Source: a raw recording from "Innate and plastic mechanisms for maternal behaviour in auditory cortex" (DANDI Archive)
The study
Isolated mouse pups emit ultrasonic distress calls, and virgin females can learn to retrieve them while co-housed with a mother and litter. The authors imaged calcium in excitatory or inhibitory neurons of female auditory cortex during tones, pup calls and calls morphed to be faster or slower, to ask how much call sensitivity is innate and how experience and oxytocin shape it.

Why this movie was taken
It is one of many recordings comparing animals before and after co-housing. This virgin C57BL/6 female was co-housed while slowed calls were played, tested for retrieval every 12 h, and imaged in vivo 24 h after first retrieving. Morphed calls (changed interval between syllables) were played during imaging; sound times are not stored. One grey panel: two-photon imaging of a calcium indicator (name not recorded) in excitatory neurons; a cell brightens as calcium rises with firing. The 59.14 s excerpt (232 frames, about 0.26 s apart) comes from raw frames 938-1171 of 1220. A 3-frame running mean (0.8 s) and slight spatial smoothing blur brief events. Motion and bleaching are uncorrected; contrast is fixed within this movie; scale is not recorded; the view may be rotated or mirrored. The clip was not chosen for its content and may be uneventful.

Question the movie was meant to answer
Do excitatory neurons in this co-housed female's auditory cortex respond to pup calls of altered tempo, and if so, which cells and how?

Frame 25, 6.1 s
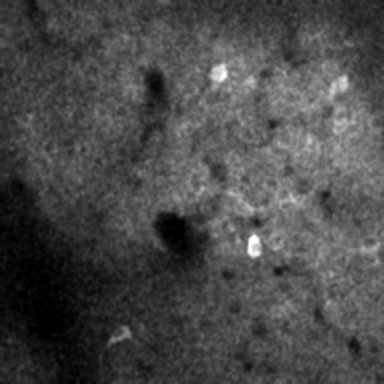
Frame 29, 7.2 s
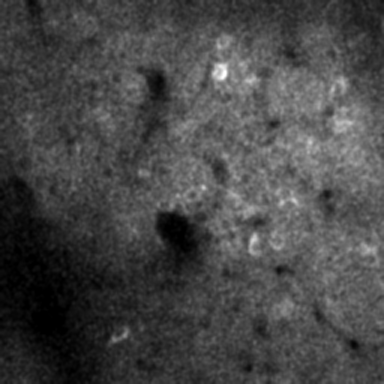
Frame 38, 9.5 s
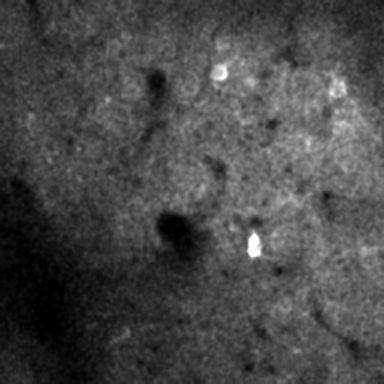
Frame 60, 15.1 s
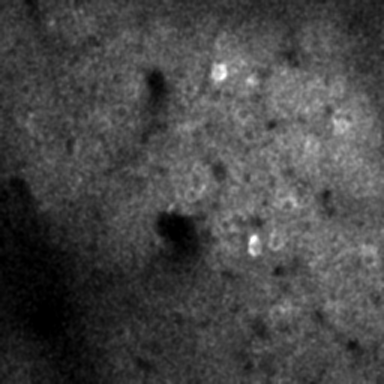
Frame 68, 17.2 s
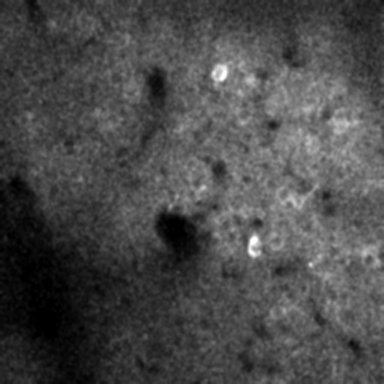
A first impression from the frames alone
One excitatory neuron fires repeated calcium bouts of very unequal length while its neighbours stay quiet. Seen: this soma goes from a faint outline to display saturation and back many times (bright at 4.9, 9.5-13.3, 17.2, 20.2, 25.3, 30.2, 45.1-48.9 and 52.2 s). Elevations last from about 1 s to about 6 s. The ring-shaped cell next to it never follows. Established: most cortical excitatory cells fire sparsely, and spike-driven calcium enters faster than it is removed. Inference: one cell far more active than the rest could be a call-tuned neuron, an intrinsically bursting cell, or a cell with unusually strong input or indicator load. The variable length is the unexplained part. A fixed call stimulus with a fixed cellular response should give more stereotyped events, whereas calls of different tempo could give different durations.

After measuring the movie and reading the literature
One busy neuron, two recordings, uneven activity bouts
In one mouse that had learned to retrieve pups, one hearing-cortex neuron lit up over and over for anywhere from half a second to nearly nine seconds in both recordings examined, but whether pup calls set the timing or length of these bouts could not be tested directly.

The tests that would settle this, sound times and spike recording, could not be run, and the trace-fitting test I had relied on does not discriminate: a fixed calcium kernel fits the real trace (R2 0.997) but also the reversed (0.982) and inverted (0.983) trace. The cause of the bouts is therefore inferred.

What is seen is firm. One bullet-shaped neuron near the large vessel brightens nearly threefold in ten elevations lasting 0.5 to 7.4 s. It is the most active detected cell in 2 of 2 post-retrieval movies of this mouse, with bouts up to 8.7 s in the second. The ring cell beside it stays flat, but two vessel-side neighbours fire once each and a lower-left cell is repeatedly active, so 'neighbours stay quiet' is too strong.

Could processing have made it? The 3-frame mean stretches brief events by about half a second and hides separate spikes, so the shortest durations are upper limits; it cannot make 7 s bouts. Clipping flattens peaks, but unclipped rim pixels show the long bout. Additional 3-frame smoothing barely changes the measured peaks. Lack of motion correction is handled by registration, with few shifts above 1 px. The excerpts are 59 s from longer recordings, so ranks may differ elsewhere in them.

The simplest reading is that longer bouts are longer spells of firing. In 7 of 10 main-movie bouts and 5 of 6 in rec_15981165 the signal falls similarly fast, whatever the bout length. Against this, two slow falls are monotonic, and longer bouts tended to fall more slowly in the main movie (p=0.064). Unequal bouts are not special to this cell: 20 of 34 cell-recordings with at least three bouts, in 6 of 6 movies, have a duration CV of at least 0.5.

No link with calls was found, which is weak evidence. A 40-frame cycle is inferred from recording lengths; crescent onsets ignore it (p=0.41), but only 2 of 6 movies show cells leaning to it, so a real response could be missed.

At baseline the same cell is weakly active in the one movie available. That is a lead about one cell, with depth and gain uncontrolled; active sets change between sessions anyway.

The nearest opened paper finds that a minority of auditory cortex neurons produces most spikes, so this is a new example of a known kind. The source paper could not be opened; its abstract does not treat single-cell bout lengths.

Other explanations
1. Call-driven bouts with tempo setting length (about 15%). Decisive test (sound times) cannot be run. For: morphed calls were playing. Against: an inferred 40-frame (10.24 s) cycle, from recording lengths minus 20 all being multiples of 40, shows no preferred phase for crescent onsets in the two post-retrieval movies (joint p=0.41 at 40 frames, 0.87 at 20, 0.89 at 80). The positive control is weak: active cells lean to 40 frames in only 2 of 6 movies (baseline p=0.004, NV77 p=0.011, uncorrected over 18 tests; rank 3 and 5 of 51 periods), with a similar phase. In the other 4 movies p was 0.14 to 0.86, so the test could miss true responses. rec_15981165 gave p=0.03 at 80 frames across its cells, also uncorrected.
2. Focus or motion artefact (under 3%): ring and vessels stay visible while the soma nearly triples; silences in rec_15981165 occur with shifts of 0.4 px or less.
3. Clipping or averaging (under 5% as the cause; see report).
4. Overloaded or damaged cell (under 5%): it returns to background and the nucleus appears dark between bouts.
5. Slow or variable calcium removal (about 5%): the two slow monotonic falls fit this.
6. Movement-related pause at 34-44 s: follows the 33 s shift, but n=1, and long silences without movement occur in rec_15981165.
Intrinsic bursting versus strong synaptic drive cannot be separated.

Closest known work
Nearest: PMC2214813 (opened): cell-attached recordings in awake rat auditory cortex; lognormal rates, about 16% of neurons give 50% of spikes. Same: a few cells carry much of the activity. Differs: rat, electrical, no pup experience. Left as new: only this cell, its bout lengths and its repeat in a second recording.
PMC7459331 (opened): about 5% of mouse layer 2/3 auditory cells give prolonged bursts to a trained sound, largely absent in untrained mice. Differs: those are reliably sound-triggered; not shown here.
PMC8376248 (opened): in visual cortex less than half of neurons stay active across sessions. Same: active set changes.
PMC6968873 (opened): spontaneous auditory cortex networks over weeks, stable core and variable periphery. Differs: correlations, not bouts.
PMC8387235 (opened): similar co-housing; no single-cell bouts in the passages read.
PMC3527822, PMC10499203 (abstracts only): state and locomotion suppress auditory cortex cells; relevant only to the pause.

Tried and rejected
Focus, drift, repeated frames, bleaching, clipping. Fixed rhythm: autocorrelation peak only 0.21 at 6.9 s; strongest onset period 13 frames, untested for significance. Locking to 20, 40 or 80 frames. Ensemble with the cell at x120 y335: r=0.30, p=0.058. Negative correlation with x145 y172: r=-0.33, p=0.034 one-sided, 1 of 7 cells, not corrected. Kernel fit as proof: rejected by its own reversed and inverted controls. My earlier statement that all three slow falls were interrupted by a renewed rise was wrong for the bout at 29.4 s.

